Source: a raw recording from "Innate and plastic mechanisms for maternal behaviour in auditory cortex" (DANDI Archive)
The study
Isolated mouse pups emit ultrasonic distress calls, and virgin females can learn to retrieve them while co-housed with a mother and litter. The authors imaged calcium in excitatory or inhibitory neurons of female auditory cortex during pure tones, recorded pup calls and calls morphed in tempo, to ask how much cortical sensitivity to calls is innate and how pup experience and oxytocin shape it.

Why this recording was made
It is one of many. NV119 is a pup-naive virgin never co-housed with pups, a control for hearing calls under the microscope on three consecutive days; this is day 2. Calls with changed inter-syllable intervals were played; the file label includes '71b', listed as a prototypical call, but sound times are not stored. In vivo two-photon imaging of a calcium indicator (type not recorded) in excitatory neurons; cells brighten as calcium rises with firing. One grey panel, about 0.256 s per frame, 0-59.14 s, cut from raw frames 109-342 of 820. Three-frame running mean (0.8 s) and slight smoothing blur fast changes; contrast is fixed. No motion or bleaching correction; scale not recorded; view may be rotated or mirrored.

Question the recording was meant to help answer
Which excitatory neurons, if any, change in brightness during the session, when, and are changes isolated or shared across cells?

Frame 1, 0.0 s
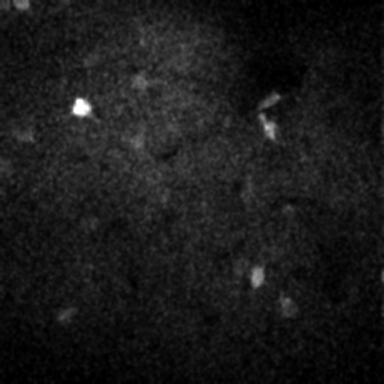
Excitatory neurons of a virgin female's auditory cortex, probably in the upper layers that two-photon imaging usually reaches, are filmed here with a calcium indicator. When such a neuron fires, calcium enters through voltage-gated channels, binds the indicator and brightens the cell body; pumps and exchangers then clear it over roughly a second, so brightness is a slow, smoothed report of spiking. In other auditory cortex recordings these neurons fire sparsely, held in check by local inhibition, and only a minority respond to any one sound. The experiment asks whether cells in a female without pup experience respond to pup calls as syllable timing is altered, though call times are unknown here.

At this moment most of the population looks quiet: one compact soma is very bright, a handful of others are moderate or faint, and a dim haze between them probably comes from axons and dendrites of many labelled cells. Dark gaps and the large shadowed area beside two elongated bright bodies are probably blood vessels, which carry no indicator. A single frame cannot separate firing from strong expression or an unhealthy, calcium-loaded cell, so the brightest soma is not yet evidence of activity; only rises and decays over time will show that.

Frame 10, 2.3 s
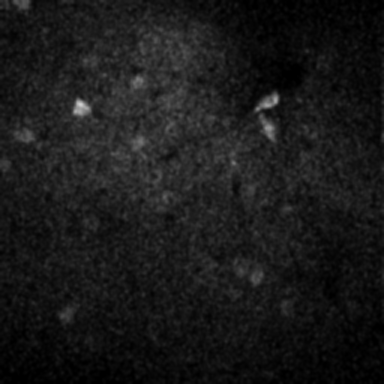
At least two excitatory neurons are losing signal together, as expected if they fired before this clip began and are now pumping calcium out. The brightest soma dims steadily over 2.3 s but stays well above its neighbours, while the bright cell across the field falls further, close to the level of the faint cell beside it; a dimmer neighbour fades too. The brightest soma's signal was therefore not all fixed expression, as the first note left open.

The upper of the two elongated bodies beside the shadowed area brightens late, around 2.0-2.3 s, while its partner does not, so any new firing there would be isolated.

A small shift in imaging depth could explain part of this: the brightest soma changes outline and loses its short process, and faint ring-shaped cells appear mid-field. The shared fading is thus suggestive of earlier co-activation, not proof, and without sound times it cannot be tied to a call.

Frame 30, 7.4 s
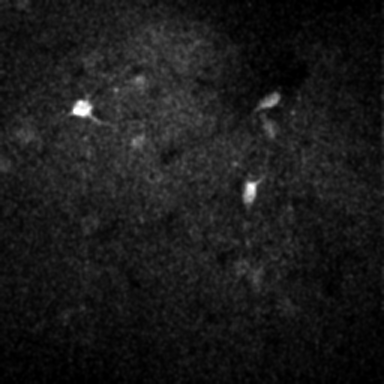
Three excitatory neurons probably fire here, mostly on their own schedules. The upper elongated cell completes the rise begun near 2 s, peaks by 2.8 s and decays to just over half by 4.9 s, then fires again and peaks near 5.9 s. Two fast rises with slow decays, while its lower partner only dims, look like two bouts of spiking followed by calcium clearance.

A cell below the elongated pair, barely above the haze until 4.1 s, is clearly bright by 4.9 s, sags by 6.7 s, then rises higher by 7.4 s. The brightest soma drifts down until about 6 s, then climbs in two steps: a first rise from 6.4 s, before the lower cell moves, and a second at 7.4 s together with it. Only the second step is therefore shared; it could reflect common input, perhaps a call, or chance.

The brightest soma's process returns as the soma brightens, probably because spikes invading the dendrite also admit calcium. That weakens the earlier suggestion that its loss was a depth shift, though some focal drift remains possible, since several faint cells dim. The two moderate neurons barely change, arguing against a field-wide brightness change and for sparse activity.

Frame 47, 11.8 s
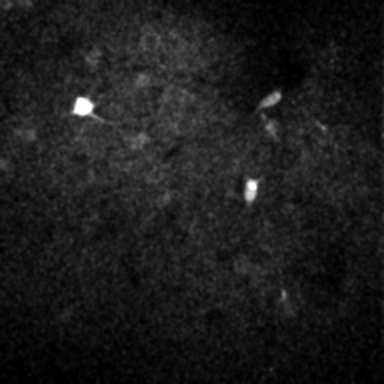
The two most active excitatory neurons probably complete one shared calcium transient and begin another. The brightest soma and the cell below the elongated pair both peak near 8.0 s, with processes visible on each, then fade as calcium is cleared, although the soma's core stays at the display ceiling and hides much of its course. The lower cell loses more than half its signal by a low at 11.0 s, and both rise again by 11.8 s. A fast rise with a slow decline fits a burst of spikes followed by extrusion. Two coincident rises about 4 s apart make common input, perhaps a repeated call, more plausible than before, though a shared brain-state fluctuation would also do it.

The upper elongated cell more than doubles between 8.4 and 9.5 s while those two fade, then decays over about 2 s. This is its third rise of similar shape and size, and its partner close beside it stays level, so it most likely fires on its own rather than moving into focus.

The tissue does move, however: from about 10 s the whole field slips slightly sideways, the mid-field vessel changes shape, and new neurite fragments appear at 11.8 s. The returning process was therefore weaker evidence against focal shift than I suggested. The two moderate neurons stay nearly flat, so activity remains sparse.

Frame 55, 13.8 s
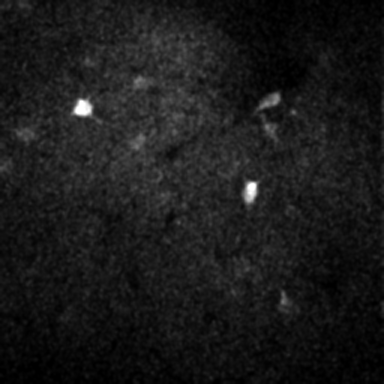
The two active excitatory neurons rose together at 11.8 s but now part ways. The brightest soma's core stays at the display ceiling, yet its edge and process are strongest near 12.0 s and weaken through 13.8 s, as expected if firing has slowed and calcium is being cleared. The cell below the elongated pair instead fires again by itself: it sags by about a sixth to 12.5 s, climbs to a higher peak at 13.3 s, and has begun to decline by 13.8 s. This is a separate second burst rather than steady spiking, and the soma does not visibly join it. Common input may start both cells, but it does not set how each continues, which weakens the case for one simple shared drive.

A star-shaped neuron far below them also emerges between 12.8 and 13.8 s, mostly as a brighter short process, which could be weak firing or a change of depth.

Focus is still drifting: the mid-field vessel blurs around 12.5-12.8 s and returns, while a neurite fragment vanishes. The small wavering of the elongated pair is therefore ambiguous. The two moderate neurons stay flat, so no broader recruitment is visible.

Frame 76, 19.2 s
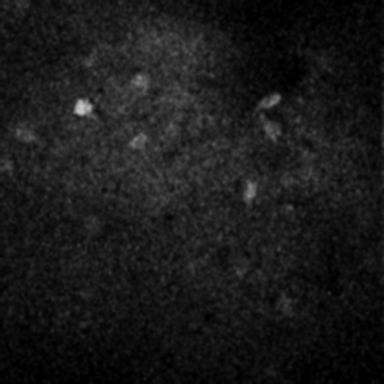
Both active excitatory neurons wind down, and neither shows a large new burst. The brightest soma strengthens once more between 14.1 and 14.8 s, with its process clearer, so it probably adds some spikes; its core then leaves the display ceiling at about 16.4 s and falls to roughly half by 18 s. The cell below the elongated pair has been fading since its 13.3 s peak and is already down by almost half at 15.6 s. It regains about a fifth by 16.4 s, perhaps a few spikes, then keeps dimming and is only modestly above the haze by 19.2 s.

These declines last several seconds, longer than the roughly one-second clearance I first quoted. Firing probably tapers off, or heavy indicator loading slows calcium removal. Nothing like the earlier joint rises recurs about 4 s after 11.8 s, which weakens the idea of a regularly repeating drive.

The star-shaped neuron far below them peaks near 14.6 s and then dims. The upper elongated cell swells slightly at the same time, so either both fire weakly or depth shifts; the mid-field vessel also blurs at 19.2 s. The two moderate neurons stay nearly flat, arguing against bleaching or a field-wide loss of signal.

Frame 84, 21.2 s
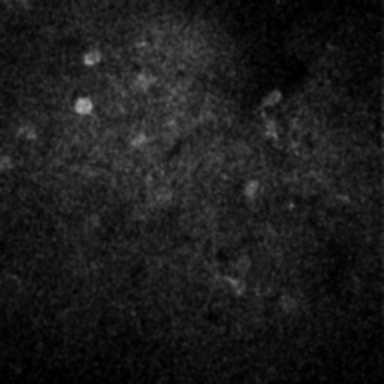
A further excitatory neuron, above the brightest soma, may have just fired. It is barely above the haze through 20.5 s, then stands out clearly by 21.0 s and stays bright at 21.2 s, with a rim brighter than its centre, as expected when the indicator is kept out of the nucleus. The two previously active cells do not join it: the brightest soma keeps fading and loses its process, and the cell below the elongated pair stays dim. If this is firing, it is separate from their earlier joint rises.

A change of depth is a serious rival explanation. Over the same second the mid-field vessel sharpens, a faint ring-shaped cell comes and goes, and a branched neurite appears far below. The lower elongated body also turns into a thin process around 20.0 s, then breaks up, so part of it is probably a neurite slipping through the focal plane. A slow decay in the new cell while focus holds would favour firing.

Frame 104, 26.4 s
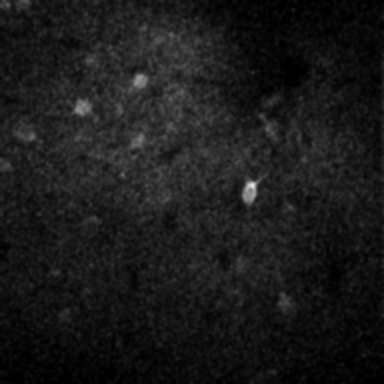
The two most active excitatory neurons now fire separately. The brightest soma jumps between 21.2 and 22.0 s, its process reappearing, while the cell below the elongated pair stays dim. The soma then fades smoothly, ending below its starting level as calcium is cleared. The lower cell fires only between 25.6 and 26.4 s, brightening sharply along with a process, and the first soma does not join it. Their earlier joint rises therefore need not reflect a fixed common drive: chance, or input that recruits each cell unreliably, fits better.

The upper of the two moderate neurons, nearly flat until now, also brightens and looks more compact by 26.4 s. It may have fired with the lower cell, but the change is modest and focus could contribute; its moderate neighbour stays flat.

The cell that appeared above the brightest soma dims by 22.0 s and is faint by 23.0 s. Such a decay fits a brief burst, but a neurite far below fades over the same period, so focal drift remains possible.

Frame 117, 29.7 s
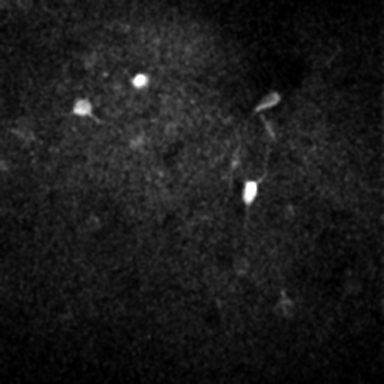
The upper of the two moderate neurons, nearly silent for 26 s, now fires strongly. It leaps by 26.9 s, so the modest brightening at 26.4 s was the start of a real response. Its core then stays at the display ceiling to 29.7 s, hiding much of its decline; its glowing edge is widest near 27.4 s and shrinks by about half, so calcium is probably already being cleared. The cell below the elongated pair, which began rising slightly earlier, peaks with it at 26.9 s, then fades until 29.2 s. The brightest soma joins later, roughly doubling between 27.6 and 28.4 s, while the lower moderate neuron stays flat. Such staggered recruitment suggests overlapping input reaching a few cells, or a chance overlap, rather than one synchronous volley.

A second, tighter event follows. From 29.2-29.4 s the lower cell, the upper elongated neuron and the brightest soma all start up within about a quarter of a second. By 29.7 s the lower cell is back at its peak, the elongated neuron has nearly tripled and the soma is up by almost half, with its process clearer. This looks like a shared burst, although fine neurites appear beside the lower cell and the mid-field vessel blurs, so a depth shift may contribute. The upper moderate neuron does not join, which argues against a field-wide brightness change.

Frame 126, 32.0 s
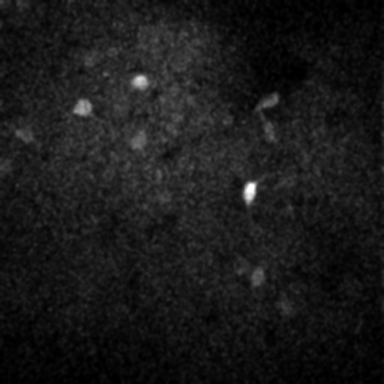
The excitatory neurons recruited over the last few seconds are now clearing calcium together. The brightest soma and the upper elongated cell first top out near 30.2 s and then dim by about half by 32.0 s. The upper moderate neuron leaves the display ceiling at about 30 s and loses nearly half of its remaining signal above rest by 32.0 s. The cell below the elongated pair holds the ceiling in its core until about 31.5 s, which hides its early decline, then visibly dims.

The fine neurites beside that cell vanish by about 30.5 s while it and the upper elongated cell remain bright. Their jump at 29.7 s was therefore more probably a real shared burst than a depth shift alone.

The neuron far below them that was bright as the clip began, and faded within seconds, returns. It rises from the haze to a clear small soma between 31.0 and 31.7 s and holds to 32.0 s, reaching about a third of its opening brightness. Its ring-shaped neighbour does not rise and its star-shaped neighbour fades, so it most likely fires alone, a little, though a changing focal plane is not excluded.

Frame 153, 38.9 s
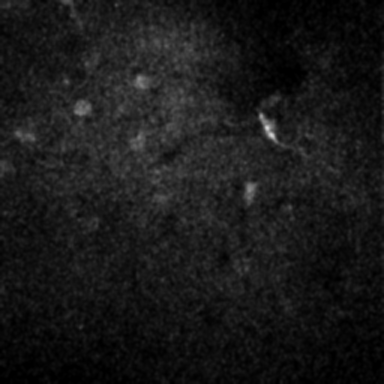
Most of the recently active excitatory neurons return toward rest, with no clear shared burst for almost seven seconds. The cell below the elongated pair fades to about 37 s, pausing only near 33 s, and the upper moderate neuron and upper elongated cell dim alongside it, as expected when firing tapers and calcium is cleared. The neuron far below that rose at 31.7 s loses half its signal in under 2 s and is nearly lost by 34.3 s, the decay expected after a brief burst.

The brightest soma then fires a small burst of its own: from a low at 36.1 s it more than doubles by 37.1 s and loses half of that rise within a second. The process stays faint, so this burst probably involves fewer spikes than its earlier ones. The cell below the elongated pair follows with a weaker rise, by about half, at 37.9 s.

The lower elongated body brightens abruptly between 37.9 and 38.9 s, along with a thin process running away from it. It may have fired alone, with calcium also entering the dendrite. Depth changes too, however: a neurite appears at the far edge and the mid-field vessel lengthens. A bright neurite entering focus could therefore explain part of the jump; a slow decay at stable depth would favour firing.

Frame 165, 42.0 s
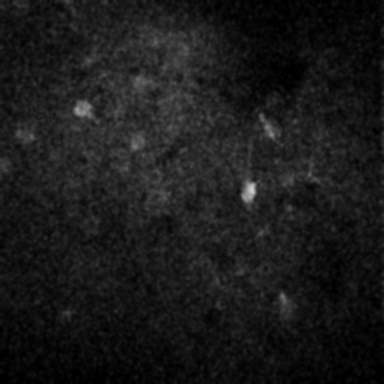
The cell below the elongated pair fires a new burst by itself: its soma is still dim at 39.4 s, leaps by 39.9 s and peaks near 40.5 s with short processes at both ends, then fades through 42.0 s as calcium is cleared. No other neuron jumps with it. The lower elongated cell had brightened about a second earlier and is already declining, so any input they share reaches them at different times.

That elongated cell dims gradually over 3 s while keeping its outline, the slow decay expected after firing, which makes a real burst more likely than a neurite merely slipping into focus.

The brightest soma brightens modestly by 41.5-42.0 s with its process, perhaps a small late response. A neuron far below emerges from about 41.0 s, but by 42.0 s a thin straight process above the firing cell and new neurites beside it also appear, so depth is shifting and these late changes, including the upper moderate neuron's fading, remain ambiguous.

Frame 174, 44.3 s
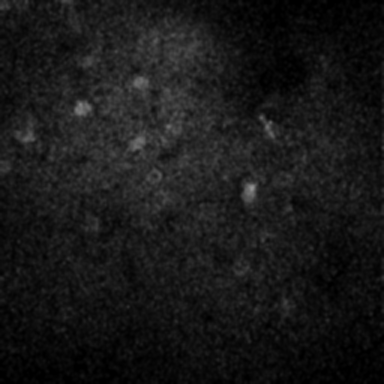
The cell below the elongated pair is recovering from its solo burst: its soma dims through 44.3 s and the process above it is lost, as calcium is cleared over several seconds. The brightest soma finishes the late response begun near 42.0 s: it peaks at 42.5 s at roughly one and a half times its earlier level, loses its process by about 43.0 s, and is back at that level by about 44 s. This was probably a small, brief burst. No neuron shows a large abrupt rise.

The two moderate neurons look crisper, the upper by 42.5 s, but their total signal hardly changes, so this is not evidence of firing. A depth change explains it better: a ring-shaped cell below them sharpens, its dim centre probably an indicator-free nucleus, and another faint ring appears farther below the fading active cell. The star-shaped neuron far below sinks into the haze. The upper moderate neuron's earlier fading was therefore probably partly focal.

The lower elongated body narrows to a thin, kinked process, which weakens my reading of its slow dimming as mainly calcium clearance from a soma.

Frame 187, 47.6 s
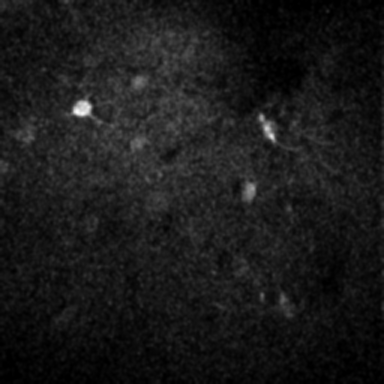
Two excitatory neurons probably fire together after about three quieter seconds. Between 47.1 and 47.6 s the brightest soma leaps and its process becomes distinct, while the lower elongated body brightens sharply across the field and a thin, curved process appears from its lower end. This pairing is new: the soma's earlier joint rises were mainly with the cell below that body. That cell fades until about 46.6 s and then gains about two thirds by 47.6 s, small beside its own bursts, so it joins weakly at most. Input that recruits a changing few cells, perhaps from a call or a brain-state fluctuation, fits better than a fixed pair, though chance overlap remains possible.

The elongated body also brightened with a process at 38.9 s, so it is probably a neuron with its dendrite, and I may have discounted its slow calcium decay too readily at 44.3 s.

Focus still contributes: fine neurites appear beside it, and the star-shaped neuron far below emerges from 47.1 s with a fragment nearby. The two moderate neurons show no rise, arguing against field-wide brightening.

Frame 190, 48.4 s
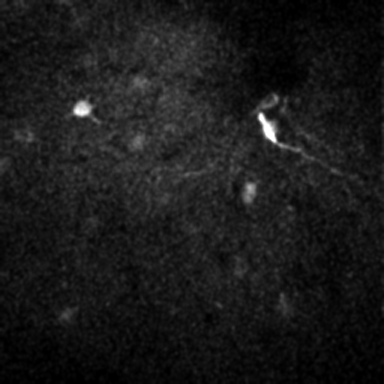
The lower elongated neuron probably extends its burst into a large calcium transient, while its partner in the joint rise, the brightest soma, tops out near 47.9 s and then eases. The elongated body climbs through 47.9 s to the display ceiling by 48.1 s, and its process brightens and can be followed much farther from the cell. A dendrite cannot grow that fast; spikes invading it probably let calcium in along its length, revealing more of a process that was already there. This strengthens the reading of one neuron with its dendrite, though ceiling brightness hides any later peak.

The upper elongated cell, almost lost at 47.6 s, brightens about fourfold by 48.4 s as a dim-centred outline, probably cytoplasm around an indicator-free nucleus. It may be firing just after its neighbour. Focus is moving too, however: the mid-field vessel fades and a neurite appears just below it, so part of this rise, and the brightest soma's shortened process, are ambiguous. The cell below the pair creeps up only a little and the upper moderate neuron does not brighten, so the strong rise remains local.

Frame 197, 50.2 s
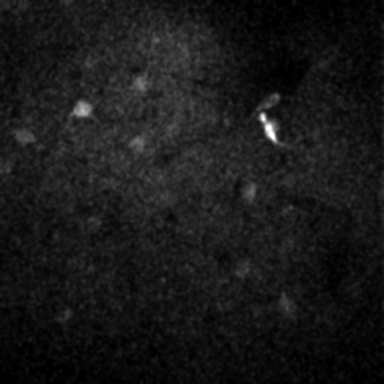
The lower elongated neuron passes the peak of its burst near 48.6 s and clears calcium, dendrite first. Its process loses most of its extra brightness and shortens to a stub by 50.2 s, while the soma, whose core leaves the display ceiling at about 49.4 s, gives up only about a third. A higher surface-to-volume ratio speeds calcium decay in small neuronal compartments (PMC2034355), so a thin dendrite can empty faster than a soma, though part of the process may simply be leaving the focal plane. Its partner, the brightest soma, dims steadily and loses its process, so its own burst was probably shorter. The cell below the pair falls by about half.

The upper elongated cell peaks at 48.6-48.9 s and then decays, losing half its rise in about 1.5 s. That shape resembles its earlier transients and favours a small burst just after its neighbour's, although depth is changing over the same period: the mid-field neurite disappears by about 49 s, the vessel darkens again, and the cell turns from a hollow to a more filled outline, as if the plane is leaving its nucleus. The slight changes in the neuron beyond the brightest soma and in the moderate neurons are too small to count as firing.

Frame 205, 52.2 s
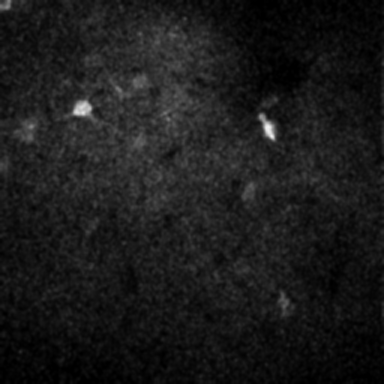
The brightest soma probably starts another burst. It fades slightly and loses its short processes through 51.7 s, then brightens by 52.0 s and doubles by 52.2 s, with processes emerging on both sides. The lower elongated neuron is slightly ahead of it: its calcium decay halts at about 50.9 s, and its soma regains brightness, by up to a fifth at its centre, until 51.7 s before fading again. It may have fired a few extra spikes, but its outline broadens and its dendrite stays lost, so a depth change could account for so small a rise. By the time the brightest soma leaps, this cell is already declining. Their synchronous pairing at 47.6 s therefore does not simply repeat, which fits input that recruits a changing few cells, or chance.

A neuron at the far corner, beyond the brightest soma, also emerges by 51.5 s and stays bright with a dimmer centre. It may have fired slightly earlier, but it is cut off by the edge and a depth change could reveal it.

Focus is certainly shifting: neurites appear beside the brightest soma at 52.2 s, a faint ring-shaped cell comes and goes mid-field, and the moderate neurons and upper elongated cell dim. Part of the soma's rise may therefore be focal, and a slow decay would support firing.

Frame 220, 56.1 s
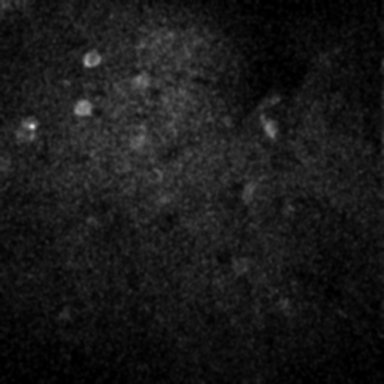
The burst that began near 52 s in the brightest soma now looks real: the soma and its processes peak at 52.7 s, the processes are lost by about 54 s, and the soma fades smoothly through 56.1 s. That slow decay is the support for firing I was waiting for. Neurite segments nearby flare at 52.7 s and largely vanish by 54.3 s, which could be brief dendritic calcium or passage through focus. The lower elongated neuron keeps dimming, well below its earlier ceiling, as calcium is cleared.

A neuron above the brightest soma, probably the one that appeared at 21.0 s, then likely fires alone. It is a faint outline from 54.3 to 55.3 s and a bright rim around a dim centre by 56.1 s. Because it was already faintly in view, firing is more likely than at 21.0 s, though focus could contribute. A bright spot within the neuron beyond the brightest soma intensifies too, but it has flickered before, so it is weak evidence of joint activity.

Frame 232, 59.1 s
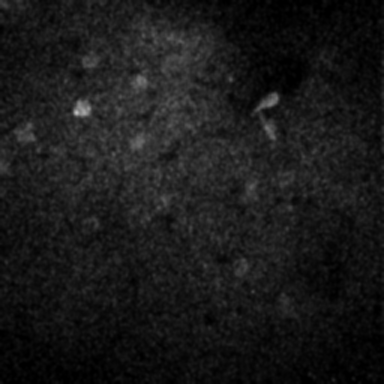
The upper elongated neuron probably fires as the clip ends, and the brightest soma rises with it more slowly. The elongated cell is a faint outline until 57.1 s, brightens abruptly by 57.6 s and peaks near 58.1 s as a bright rim tapering into a process, then dims slightly and its centre fills. The brightest soma reaches a low near 56.8 s, starts up by about 57.6 s and climbs gradually until 58.6 s, to about half the height of its 52.7 s burst. Their onsets are too close to order, so overlapping input could recruit both, or the overlap could be chance.

Focus adds doubt: the elongated cell's hollow-to-filled change suggests the plane is leaving its nucleus, and the mid-field vessel keeps changing. Its neighbour, the lower elongated neuron, only dims slowly, arguing against general brightening there.

The neuron above the brightest soma fades from 56.1 s to a faint outline by 59.1 s, supporting a brief solo burst. The neuron beyond the brightest soma loses its bright spot, and the moderate neurons stay nearly flat. Activity thus remains confined to a few cells in changing combinations; without sound times, none can be assigned to calls.

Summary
Excitatory neurons in the auditory cortex of this pup-naive female probably fire in sparse bursts. Spikes admit calcium, which brightens the indicator until pumps and exchangers clear it. The upper elongated neuron fires three times on its own, peaking near 2.8, 5.9 and 9.5 s. The brightest soma and the cell below the elongated pair rise together at 7.4 and 11.8 s; the lower cell then fires again alone, peaking at 13.3 s, and both decline to 19.2 s. After that they often separate: the brightest soma rises at 22.0 s and, weakly, at 37.1 s, the lower cell at 39.9 s. From 26.4 s the lower cell, the upper moderate neuron and then the brightest soma are recruited in a stagger, and at 29.2-29.7 s the lower cell, the upper elongated neuron and the brightest soma rise almost together. The lower elongated neuron rises at 38.9 s and more strongly at 47.6-48.1 s, when its long dendrite also fills with calcium. Smaller events follow near 48.6, 52.7, 56.1 and 58.1 s. Most other neurons stay near the haze, consistent with sparse auditory cortical firing in awake rats (PMC2214813), although weak spiking could escape detection and the tissue shifts, most clearly at 10-12 and 20-22 s.

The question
The movie answers partly. Five excitatory neurons change convincingly and strongly: the brightest soma, the cell below the elongated pair, the upper moderate neuron and the two elongated neurons. A neuron far below decays from a bright start and probably fires weakly at 31.7 s, and the neuron above the brightest soma probably fires at 56.1 s; its similar brightening at 21.0 s coincides with tissue movement. Changes are both isolated (2.8, 5.9, 9.5, 13.3, 37.1, 39.9 and 56.1 s) and shared by a few cells (7.4, 11.8, 26.9, 29.7 and 47.6 s), in varying combinations. The lower moderate neuron stays flat, arguing against field-wide brightening. Faint cells are uncertain because depth shifts can mimic firing. In another recording of this field on the same day, several neurons that are dim or unseen here brighten strongly, so silence here does not mean an inactive cell. Without sound times, this clip cannot show call responses, tempo tuning or an effect of inexperience.

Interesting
The lower elongated neuron's dendrite brightens with its soma at 47.6-48.4 s, then loses most of its signal by 50.2 s while the soma loses about a third. This could mean back-propagating spikes and faster dendritic clearance; I am moderately sure, since the process may leave focus. Fast volumetric imaging with somatic patch recording would test it.

Decay differs between events. Small transients lose half their rise in about 0.8 to 1.8 s, but the upper moderate neuron needs about 2.3 s even after leaving the display ceiling at 30 s. Continued spiking or calcium buffering by the indicator could explain this; simultaneous electrical recording across cells with different indicator levels would separate them.

Co-active partners change: the brightest soma rises with the cell below the elongated pair at 11.8 s but with the lower elongated neuron at 47.6 s. When their rises are shifted in time at random, either overlap arises by chance about one time in twenty, so shared input is possible but unproven. Motion-corrected traces over the whole session, and repeated calls and silence with pupil tracking, would test it.

